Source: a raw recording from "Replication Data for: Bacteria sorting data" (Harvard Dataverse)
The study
Group A Streptococcus bacteria are carried by flow through a deterministic lateral displacement (DLD) device, a microfluidic pillar array that sorts particles by effective size. The species is non-motile, so movement is passive. Strain, flow rate and whether the bacteria were alive are not recorded.

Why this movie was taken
It is one of many clips and images of bacteria in device 1 and in batch; others show two outlets and an outlet reservoir. The authors cropped this one to about two pillar rows, in what is inferred to be the section with the first critical diameter. Flow runs left to right. Large fixed circles are pillars; small moving objects are inferred to be bacteria or clusters. Top: transmitted light (inferred brightfield), no fluorescent marker. Bottom: the same frames, lightly smoothed, with static background and pillar vibration subtracted; mid-grey means no change, dark and bright are optical contrast, and faint pillar outlines are artefacts. All 236 frames of the clip are included; frame interval and pixel size are unknown (40X by file name). The source is JPEG-compressed. No stimulus is recorded.

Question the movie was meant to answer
What path does a bacterial object take relative to the pillar rows, and how do its shape and orientation behave on the way?

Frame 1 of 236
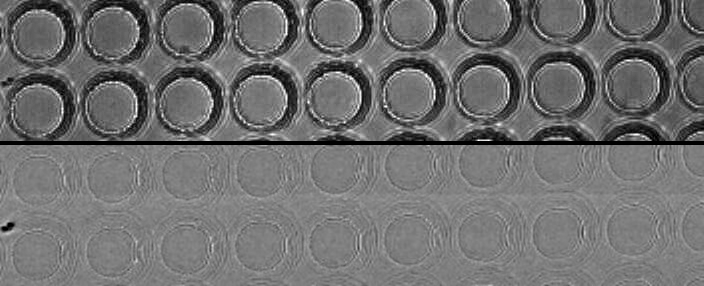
Group A Streptococcus is a non-motile coccus that divides in successive parallel planes, and daughters that stay attached form pairs and chains. The objects a DLD device must sort are therefore often elongated rather than spherical. The fluid does all the transport here. The pillar rows are tilted slightly against the flow, so at each post a thin layer of fluid next to the pillar slips through to the adjacent lane. In general, a particle whose centre stays inside that layer zigzags along the mean flow, while one whose effective radius keeps its centre outside is bumped and follows the tilted row. For a chain, effective size depends on orientation: aligned with the flow it can act as small as its width, but tumbling or lying crosswise it acts larger. The clip tests which behaviour wins.

At the start, one bacterial object is entering from upstream, in the lane between the two rows and close to the upstream shoulder of the lower row's first pillar. Background subtraction shows it as an elongated, lobed body with its long axis oblique but nearer to along-flow than crosswise. That fits a pair, short chain or small cluster, though single cocci are not resolved. No other body of similar contrast is in view, so close neighbours should not disturb its path, although a fainter one could hide among the pillar fringes. Its mode cannot be judged yet.

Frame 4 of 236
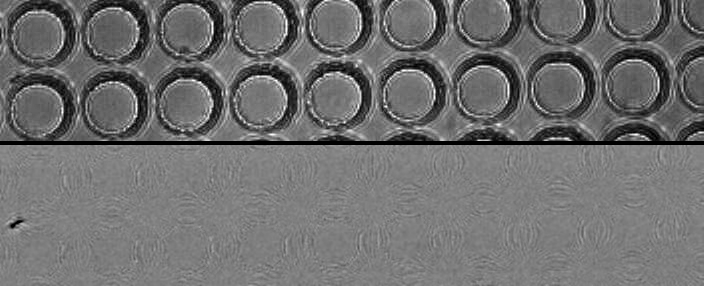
Flow is now carrying the bacterial object up over the upstream shoulder of the lower row's first pillar and into the narrowing between the two rows. It advances in small steps that begin to lengthen, and it climbs as it goes, as expected for a passive body on streamlines that bend around a post. Because the lane is narrowing, it nevertheless comes slightly closer to the pillar's surface.

The long axis stays oblique, leading end tilted away from the pillar and roughly along the direction of travel, so the object slides in lengthwise without tumbling. Fluid accelerates into a constriction, and that stretching flow probably helps hold an elongated body in line.

Two joined lobes are now clearer, a bulkier trailing one and a slimmer leading one, which favours a pair or short chain. The leading end's thinning is more likely a slight roll or focus shift than bending or growth. The object has not cleared the pillar, so bump or zigzag remains undecided.

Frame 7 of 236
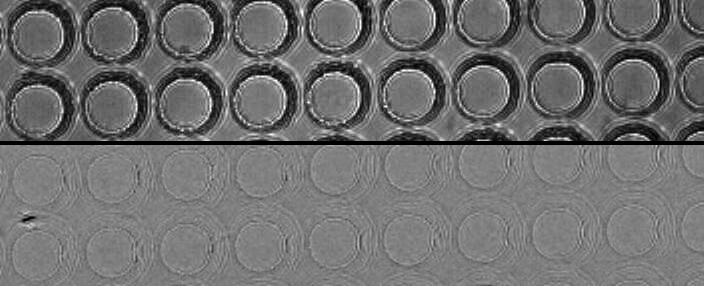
The flow is drawing the bacterial object into the throat between the first pillars of the two rows and turning it more nearly parallel to the lane. Its climb over the lower pillar's shoulder flattens while its long axis lowers from clearly oblique to a shallow tilt. Passive alignment explains this: streamlines level out near the pillar's crest, and shear plus stretching rotates an elongated body toward the local flow. The last forward step is longer than the two before, consistent with fluid speeding up in the constriction, though one step is thin evidence.

The object keeps its length and stays straight, so the cells appear firmly joined. Its two ends now look more equal in thickness, which supports roll or focus, rather than a real size difference, behind the earlier bulky trailing lobe. Lying lengthwise, it presents mainly its width to the pillar, so its effective size is probably small here. It has not yet passed the crest, so bump or zigzag remains open.

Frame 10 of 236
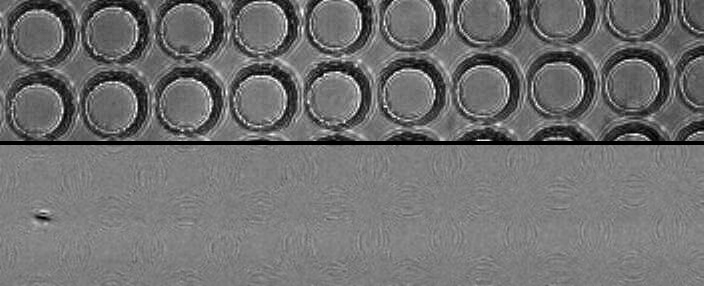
The flow has carried the bacterial object over the crest of the lower row's first pillar and is rotating it steadily. Its leading end goes from tilted away from that pillar, through level with the lane near the crest, to dipping about 10 degrees toward the gap downstream. Alignment with the lane was therefore only a passing stage. Diverging, slowing flow beyond the crest would turn an elongated body this way, because it amplifies any small tilt away from the flow. Velocity shear is probably the lesser cause here, since the object passes close to mid-gap, where shear should be weak. Whether this becomes a full tumble is unclear.

The object stays straight with nearly constant length, consistent with firmly joined cells. Its steps are now even and about twice as long as at entry, so it is riding fast fluid in the throat.

Its centre passed slightly beyond mid-gap from the lower pillar, with clear fluid between them. That leans toward staying in the lane. With a row tilt of only about 1 in 23, however, a zigzagging particle would drop a lane only about once in 23 pillars, so one passage says little.

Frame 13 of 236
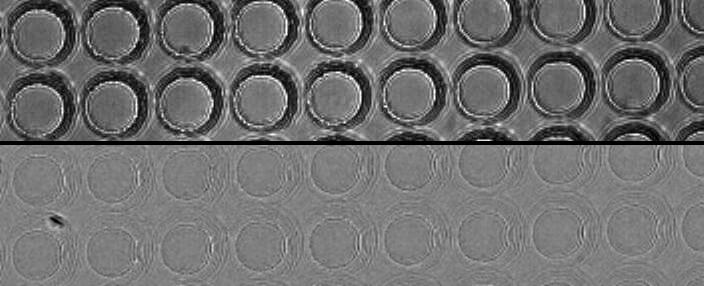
The flow is now carrying the bacterial object out of the throat and down over the downstream shoulder of the lower row's first pillar. Its centre sinks gently and steadily, as expected where streamlines spread into the wider space behind a post.

The object keeps rotating in the same direction, its leading end dipping further each frame, from a shallow tilt to roughly a third of a right angle. This is steeper than its path, which slopes down by only about 13 degrees, so it is not simply pointing along its travel. Slowing, spreading flow stretches fluid across the lane and would turn a tilted body toward crosswise. Shear probably helps increasingly as the object sinks, because fluid nearer mid-lane outruns fluid beside the lower pillars. A full tumble has not occurred so far.

The body stays straight and compact, so its cells still appear joined. Greater tilt probably increases its effective width across the lane. It is now slightly below mid-gap, but some sinking behind a post is expected in either mode and does not decide between bump and zigzag.

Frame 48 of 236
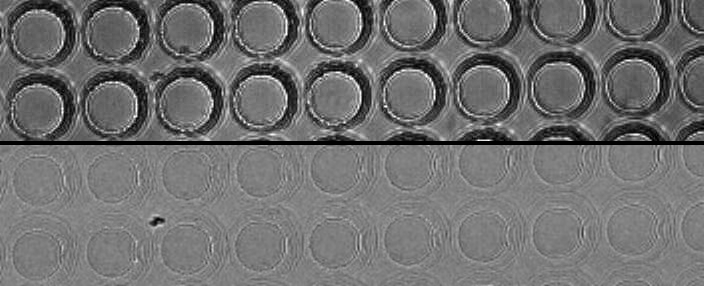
The flow has kept the bacterial object in its original lane: it passed the gap behind the lower row's first pillar and the crest of the second (near frame 33), and is now meeting the third's upstream shoulder. Fast transit at the crest gives way to steps less than half as long in the wider space, as expected when the same flow passes through a larger cross-section.

The object first tumbles, then rocks. Behind the first pillar its leading end keeps dipping until the body lies fully crosswise, near frames 20-21. It rotates on in the same sense, so the former trailing end leads when it lies level again at the second crest: a half-turn. Behind the second pillar the leading end dips only about 25 degrees, then swings back through level to tilt away from the third pillar. Spreading flow probably drives the turn, and converging flow then aligns the body by whichever way is shorter, completing the turn if it has passed crosswise and reversing it if not.

Two lobes stand out when it lies crosswise, and the outline later looks three-lobed and kinked, so a short bent chain or small cluster is plausible. The cells stay joined. A much fainter small body travels one to two pillars ahead in the same lane.

Two gaps crossed favour bumping, but with so shallow a tilt they do not prove it.

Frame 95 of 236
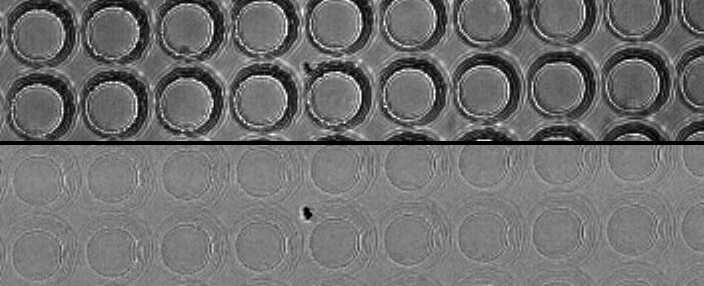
The flow has carried the bacterial object past two more lower-row pillars, the third (crest near frame 56) and the fourth (near frame 80), and it still hasn't been passed into the next lane. It now meets the fifth pillar's upstream shoulder about as far from that pillar as it was from the third. Its path has therefore climbed with the tilted row, which strengthens the case for displacement. Behind each pillar it sank, slowed in the wider space, then rose again without slipping down the gap.

The object tumbled again. Past the third crest it bent into a hook, turned crosswise by about frame 63 and rotated on in the same sense, to lie level and elongated at the fourth crest. That completes a second half-turn. Past the fourth crest its leading end again kept dipping, through about 45 degrees to nearly crosswise now. Here the dip continued even as the lane began to narrow, so shear beside the slow fluid between the lower pillars probably carries it past the angle from which converging flow could swing it back. Lying crosswise should increase its effective size, though it held its lane when aligned too.

The cells remain joined. The passing hook hints at a bent chain, and the shorter, lumpier outline may reflect tilt out of the focal plane.

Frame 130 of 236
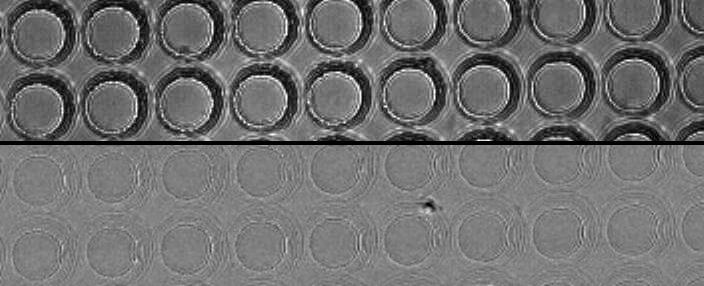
The flow is still carrying the bacterial object along the tilted row. It has passed the fifth lower pillar and the crest of the sixth (near frame 126), staying in the same lane and near mid-gap in the throat. Another gap crossed without slipping down further weakens the zigzag reading, although a rare crossing could still lie ahead.

Lying nearly crosswise at the fifth pillar was the middle of another half-turn. The object passed crosswise near frame 96 and rotated on in the same sense until it lay roughly level at the fifth crest. In the next gap it did not tumble: its leading end barely dipped before swinging up again, so it met the sixth pillar obliquely, leading end tilted away. It then levelled through the throat and began to dip just past the crest. Tumbling and rocking thus depend on whether the body passes crosswise before the lane narrows. Its steps lengthen two- to threefold from the shoulder into the throat, giving firmer evidence of faster fluid there.

The object looks like a short arch of joined lobes before the throat, again favouring a short chain; the streaky outline inside it is probably optical distortion beside the pillars, not separation.

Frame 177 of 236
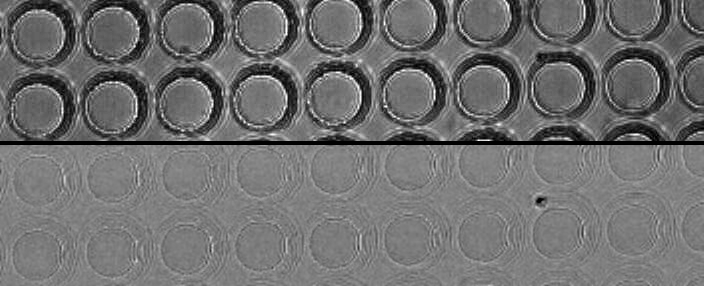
The flow is still carrying the bacterial object along the tilted row. It has passed the seventh lower pillar (crest near frame 153) and the gap behind it, and is now rising over the eighth's upstream shoulder in its original lane. Sixth to seventh crest took about 27 frames, against 23-24 for every earlier pillar. The delay arises in the wide spaces, not in the throats, where speed is unchanged. Behind the seventh pillar the object sinks deeper toward the lower row than in any earlier gap and slows to about a quarter of throat speed. Probably it rides slower fluid there, though a change of depth could also contribute.

Behind the sixth pillar the object hooked, shortened and made another half-turn, lying level and elongated again at the seventh crest. The next gap differed: it became nearly round, with no clear long axis, for about ten frames, then lobed and slightly asymmetric as converging flow drew it in. Probably the pair or chain has tipped so that it is seen partly end-on, though defocus could contribute; no separated cell is visible to suggest breakage. Rotation is therefore probably three-dimensional, so apparent length alone cannot give effective size. The object has held its lane through aligned, crosswise and now apparently tipped postures.

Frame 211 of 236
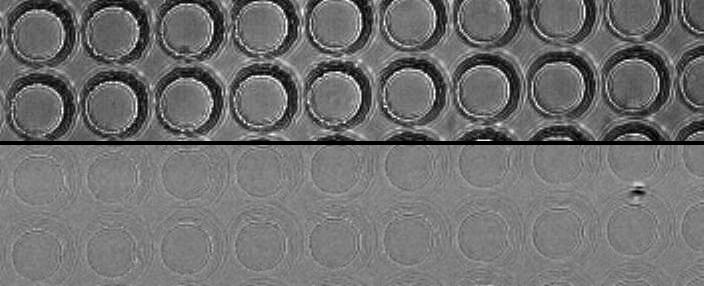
The flow has carried the bacterial object past the eighth lower pillar and the gap behind it, up to the ninth pillar's crest in its original lane. Transit has stayed slow, about 28-29 frames per pillar, because it lingers in the wide space. Entering this throat, it climbs and levels off while its steps grow about threefold, again fitting fast fluid in the constriction.

The object passes the eighth crest still compact, so this throat did not visibly stretch it out along the lane. It stays compact in the gap and opens into a hook, then lengthens obliquely, leading end tilted away from the pillar, and lies almost level at the ninth crest. Recovery of the elongated outline argues against breakage and supports reversible tipping. The hook could be a bent chain or small cluster; fringes in the throat hide individual cells.

Better evidence for displacement than counting gaps is height: the object is near mid-gap at this crest, as at every earlier one, although the row has risen by roughly a third of its spacing. Assuming mean flow runs along the field, a zigzagging body should have drawn closer to the lower pillars. No contact with a pillar is visible. A rarer crossing beyond this stretch remains possible.

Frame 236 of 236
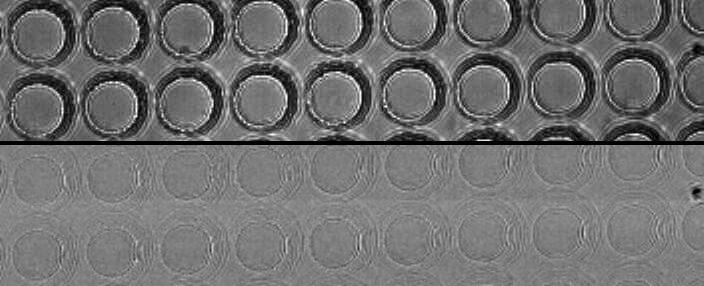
The flow has carried the bacterial object past the ninth lower pillar and the gap behind it, still in its original lane. It sinks behind the pillar as deeply as in the preceding gaps and slows again. It then climbs the tenth pillar's upstream shoulder as its steps roughly double, reaching about mid-gap again. Nine gaps without a crossing, with height following the rising row, make displacement the best-supported mode. The row has risen by a little under two-fifths of its spacing, so a rarer crossing downstream is not excluded.

Level and elongated at the ninth crest, the object becomes compact, nearly round and strongly dark in the gap. This fits a pair or short chain tipping toward end-on, with more cell material in the light path. On the tenth pillar's shoulder it becomes lobed and lengthens slightly across the lane rather than along it, so converging flow has not aligned it by the time it leaves the field. Its path repeats while its posture varies, probably because each entry angle sets the next rotation. The lobes remain together, with no sign of breakage.

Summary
Group A Streptococcus cannot swim, so fluid does all the transport, and in the usual picture each pillar diverts a body only if its centre lies outside the thin layer of fluid that slips to the next lane. One elongated bacterial object, probably a short chain or small cluster, enters at frame 1. It crosses the first crest near frame 9, the third near 56, the fifth near 103, the seventh near 153 and the ninth near 210, and is on the tenth pillar's shoulder at 236. Transit takes 23-24 frames per pillar up to the sixth, then 27-29, because the object sinks deeper and lingers in the later wide spaces; throat speed does not change. It rises with the tilted row without dropping a lane.

Spreading, converging and sheared flow probably drive its rotation. It makes half-turns behind the first, third, fourth and sixth pillars, always with the leading end dipping toward the lower row, and rocks back behind the second and fifth. From about frame 160 it is often compact, probably tipped toward end-on, though it lies elongated again at 211. The lobes stay together throughout, so no breakage is seen.

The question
The movie answers this partly. The path is clear over this stretch: the object crosses nine gaps in one lane, and at each of nine crests its centre passes at nearly the same height, near mid-gap, while the row rises about a third of its spacing. That is displacement rather than zigzag. A rarer crossing further on is not excluded, and the cause is less certain than the path, because no contact with a visible pillar edge is seen.

Its orientation does not repeat. It usually lies along the flow in the throats, but not at the eighth, and in the gaps it tumbles, rocks or tips. Its posture varied without a visible change of mode. One object, with uncertain cell number and orientation in depth, cannot show how shape sets effective size.

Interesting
First, posture varies while the path repeats. The usual estimate for round posts, 1.4 times the gap times tilt to the power 0.48 [PMC8951003], gives a critical diameter near 0.3 of the gap seen here. The object's blurred width is about that and its length nearly three times it, so orientation may hardly matter; this is moderately supported, from one object. Bodies in two other clips of the set pass the crests at a similar height. Tracking many chains of known length through sections with different critical diameters, with imaging in depth, would test it.

Second, tumbling or rocking seems to depend on whether the body passes crosswise before the lane narrows. The six clear gaps fit this, but six passages of one object are few. The lobes stay joined through repeated stretching, and hooked outlines near frames 60, 134 and 196 hint at a bent chain, flexible links or a branched cluster. Cohesion is fairly sure, flexibility is not. Higher magnification with a cell-wall stain, stepped flow rates, and comparison with bodies of known stiffness would help.

Third, a much fainter body travels one to two pillars ahead in the same lane, from the second pillar near frame 5 to beyond the ninth near 200, also following the row. Its persistence rules out a passing flicker or subtraction artefact, but a single coccus, a defocused larger body and debris all remain possible. If it is really smaller than the critical size, the fluid itself may locally follow the rows, and the main object's path would be weaker evidence for bumping. Flow tracers well below the critical size, with a DNA stain, would decide.

